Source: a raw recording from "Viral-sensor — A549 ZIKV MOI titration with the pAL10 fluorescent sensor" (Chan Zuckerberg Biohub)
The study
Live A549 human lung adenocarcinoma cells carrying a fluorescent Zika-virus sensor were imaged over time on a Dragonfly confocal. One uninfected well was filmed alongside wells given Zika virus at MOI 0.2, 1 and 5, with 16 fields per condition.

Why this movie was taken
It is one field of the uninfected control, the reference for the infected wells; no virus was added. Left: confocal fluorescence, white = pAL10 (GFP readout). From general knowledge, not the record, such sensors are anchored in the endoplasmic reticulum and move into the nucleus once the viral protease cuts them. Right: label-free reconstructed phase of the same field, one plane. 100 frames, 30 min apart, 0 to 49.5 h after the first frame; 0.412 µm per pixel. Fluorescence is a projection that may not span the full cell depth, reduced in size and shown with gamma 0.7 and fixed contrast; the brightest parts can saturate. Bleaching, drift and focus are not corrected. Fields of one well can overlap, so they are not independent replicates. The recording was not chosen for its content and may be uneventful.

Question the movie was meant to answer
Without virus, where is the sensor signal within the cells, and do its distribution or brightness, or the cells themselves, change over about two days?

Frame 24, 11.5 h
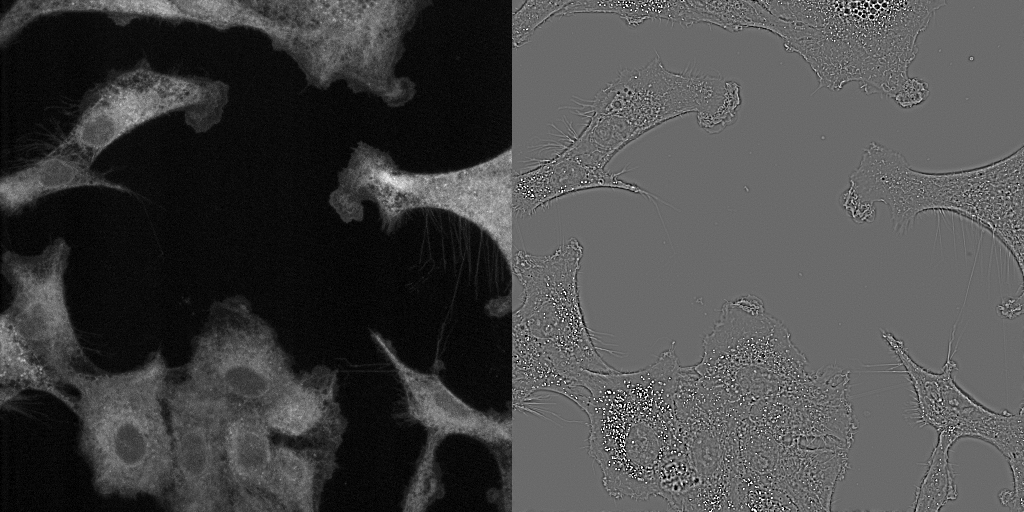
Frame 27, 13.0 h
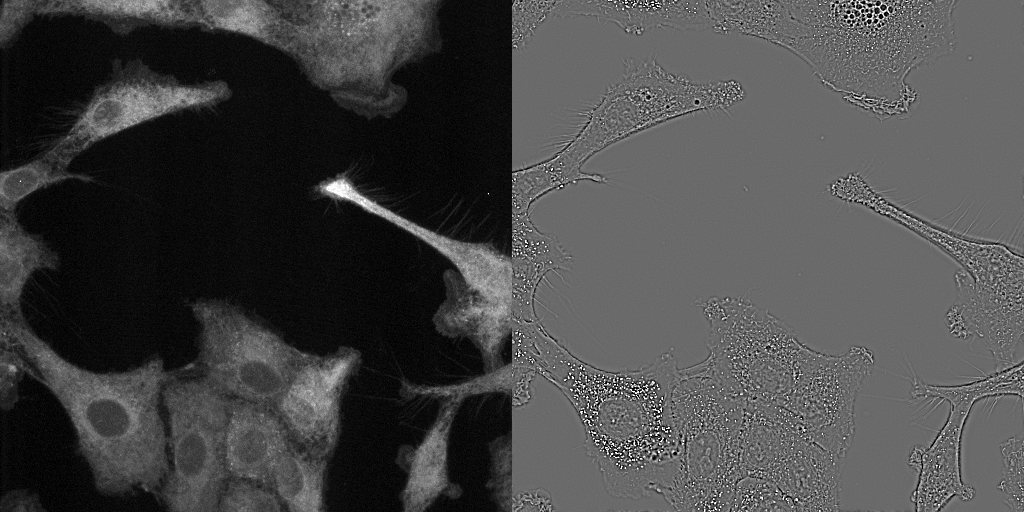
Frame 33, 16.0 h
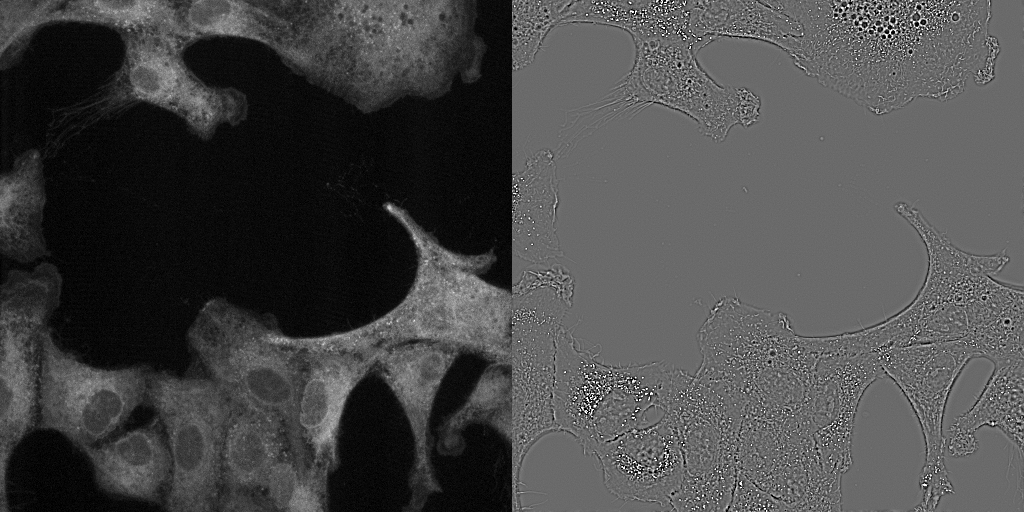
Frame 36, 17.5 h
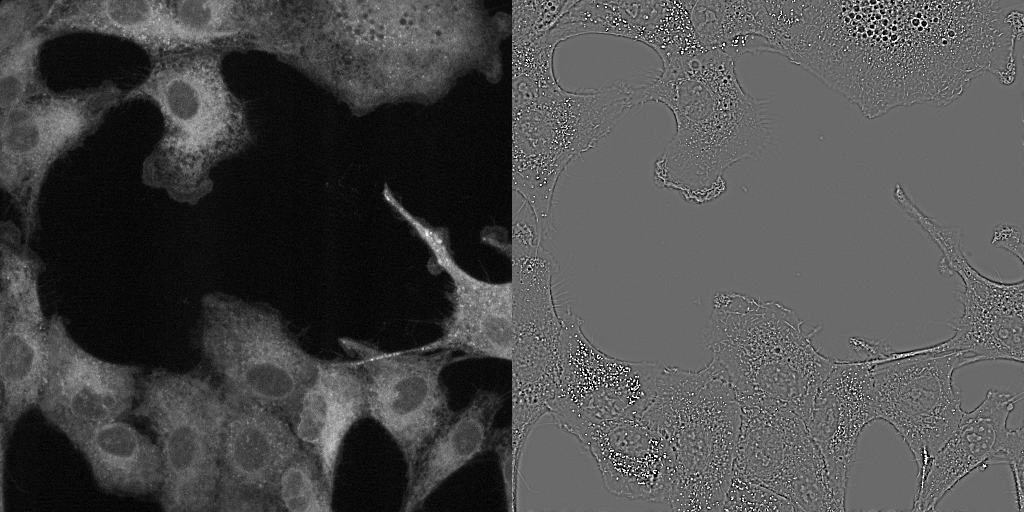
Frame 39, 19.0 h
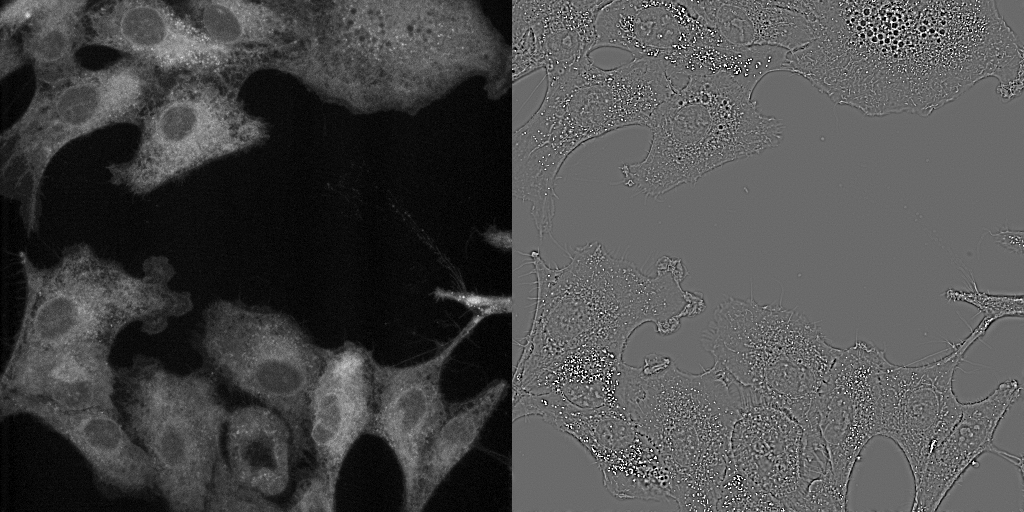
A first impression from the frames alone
A lasting bright lineage begins at one division of an ordinary-looking parent. Frames: the parent was not conspicuously bright in the island at 10.5 h. At 11.5 h one daughter is much brighter than its sister. A bright cell stays at that place through the 20s and 30s of hours, divides at about 39-39.5 h, and leaves bright progeny at 49.5 h. The notes treat the bright daughter and the later bright lineage separately, but position suggests they are one family. Inference: unequal inheritance alone should dilute with growth and turnover, so persistence over about 27 h and another division points to a heritable expression difference set near the 11.5 h mitosis, or to loss of expression in the sister and neighbours. The median falling by nearly half while this lineage does not fits silencing elsewhere, but thickness and a changing cell mix compete.

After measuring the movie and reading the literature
Bright cell family was already bright before dividing
In uninfected cells, one bright cell and its offspring can be followed for about 38 hours; its mother was already brighter than most neighbours and its sister stayed brighter than the two neighbours measured, so the brightness did not start at that division, although why it outshines its sister remains untested.

What cannot be tested comes first. Cell thickness is not recorded and the sister is cut by the bottom edge, so total sensor per sister cannot be compared. The cause of the difference between the sisters is therefore open.

The first reader proposed that a lasting bright lineage begins at one division of an unremarkable parent. The lineage is real: one family of one followed. A cell at the right edge of the lower island is in metaphase at 11.0 h and has divided by 11.5 h. Its upper daughter stays beside the oval gap, divides at 39-39.5 h and leaves two daughters, still above the field median, to the end.

The beginning is wrong. The parent outshone two reference neighbours in 8 of 8 frames before division and ranked first or second of five island cells in 7 of 8. The other daughter also outshone both neighbours in 11 of 11 frames. Brightness was a property of the family before this mitosis.

The two sisters do differ. The upper daughter's cytoplasm is brighter in 11 of 11 frames, by 1.35-fold on average, and its nuclear haze is higher in 8 of 11. Eleven other sister pairs, five in this movie and six in three other fields, ranged from 1.00 to 1.36; only three reached 1.3, one of them within this same family. So the gap lies at the top of what ordinary pairs show. I tried nuclear haze as a measure free of cell shape. It follows cytoplasm across 22 cells but not within sister pairs (rho -0.09), so it cannot settle the matter.

Shape is my favoured cause, as inference. The bright daughter is narrow beside bare substrate, its mean signal falls as its area grows (7 outlines), and its daughters are bright when compact. A projection that may miss part of the cell depth favours compact cells and could make part or all of the gap. Against this, doubling of area lowered mean signal by only about 5%. Unequal sharing at division or an expression difference together keep about a third of the probability.

The persistence argument fails because summed signal about doubled over the cycle, suggesting continued synthesis. Silencing is not supported: the sister stays above the neighbours and the lineage's own cytoplasm falls too, though less than the field, so its relative brightness rises.

Families holding a brightness set in the mother are known from mouse stem cells (PMC6418128). What is added is one A549 example in one well, without a paper attached.

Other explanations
1. Unequal share of ER or sensor at division: about 17%. For: D1/S mean signal 0.295/0.210 at frame 24 and 0.320/0.256 at 25; nuclear haze higher early. Against: D1 was compact then; nuclear gap shrinks from frame 30; S is cut by the edge.
2. Expression difference between sisters set near that mitosis and inherited: about 15%. For: gap in 11 of 11 frames over 6.5 h; relative brightness persists after the second division. Against: parent and S already bright; the gap can be followed for only those 6.5 h against the sister, so its heritability is untested. G1/G2 themselves diverge to 1.35, which argues against a faithfully inherited level.
3. Silencing in S and neighbours: about 3%. For: field median falls. Against: S stays above N1 and N2 in 11 of 11; the lineage's cytoplasm also falls; the early drop, spreading, cell mix and bleaching compete.
4. Tracking error: about 2%. Both mitoses are seen; no gap beyond every second frame.
5. Saturation or illumination: about 3%. Negligible saturation; sisters lie at similar x.

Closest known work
Nearest: PMC6418128 (Phillips et al. 2019; passages read). Live tracking of mouse ES cells: sister levels correlated and then diverging, mother level passed on, families clustering round their own mean. Same: bright mother, bright family. Differs: short-lived luciferase reporter, total light per cell, about 50 sister pairs per line. It cites Sigal 2006 for 1-3 cell cycles of protein-level memory in H1299 lung carcinoma cells (not opened).
Left as new: only that one A549 family shows the same with this sensor; no new principle.
PMC3511357 (passages read): random partition explains 17% of NANOG noise by model in human ES cells; no lineage time-lapse in the passages read.
PMC9640912 (passages read): related ER-anchored protease reporter; mock cells show no nuclear increase; no sister comparison in the passages read.
PMC4417590 (GFP lentivector silencing) and PMC13337110 (symmetric ER inheritance): search openings only, not opened.

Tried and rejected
Summed signal per sister: cannot be run, parent and S are clipped. Missing part of S in a neighbouring field: edge correlations gave no match at the bottom edge (-0.10 to 0.06). Nuclear haze as a shape-free sister test: failed its check (within-pair rho -0.09). Discarding frame 36 as contaminated: withdrawn after the restricted window. Calling the gap typical: withdrawn, it is at the top of the range. other2 frame 34 nuclear value 0.116: disc misplaced, not used. Phase channel for thickness: not used, one plane and edge-enhanced in appearance. Could projection have produced it? Yes: a projection that may not span the cell makes compact cells brighter, and could produce part or all of the D1/S gap. It is less able to explain the parent and sister exceeding neighbours in every measured frame.

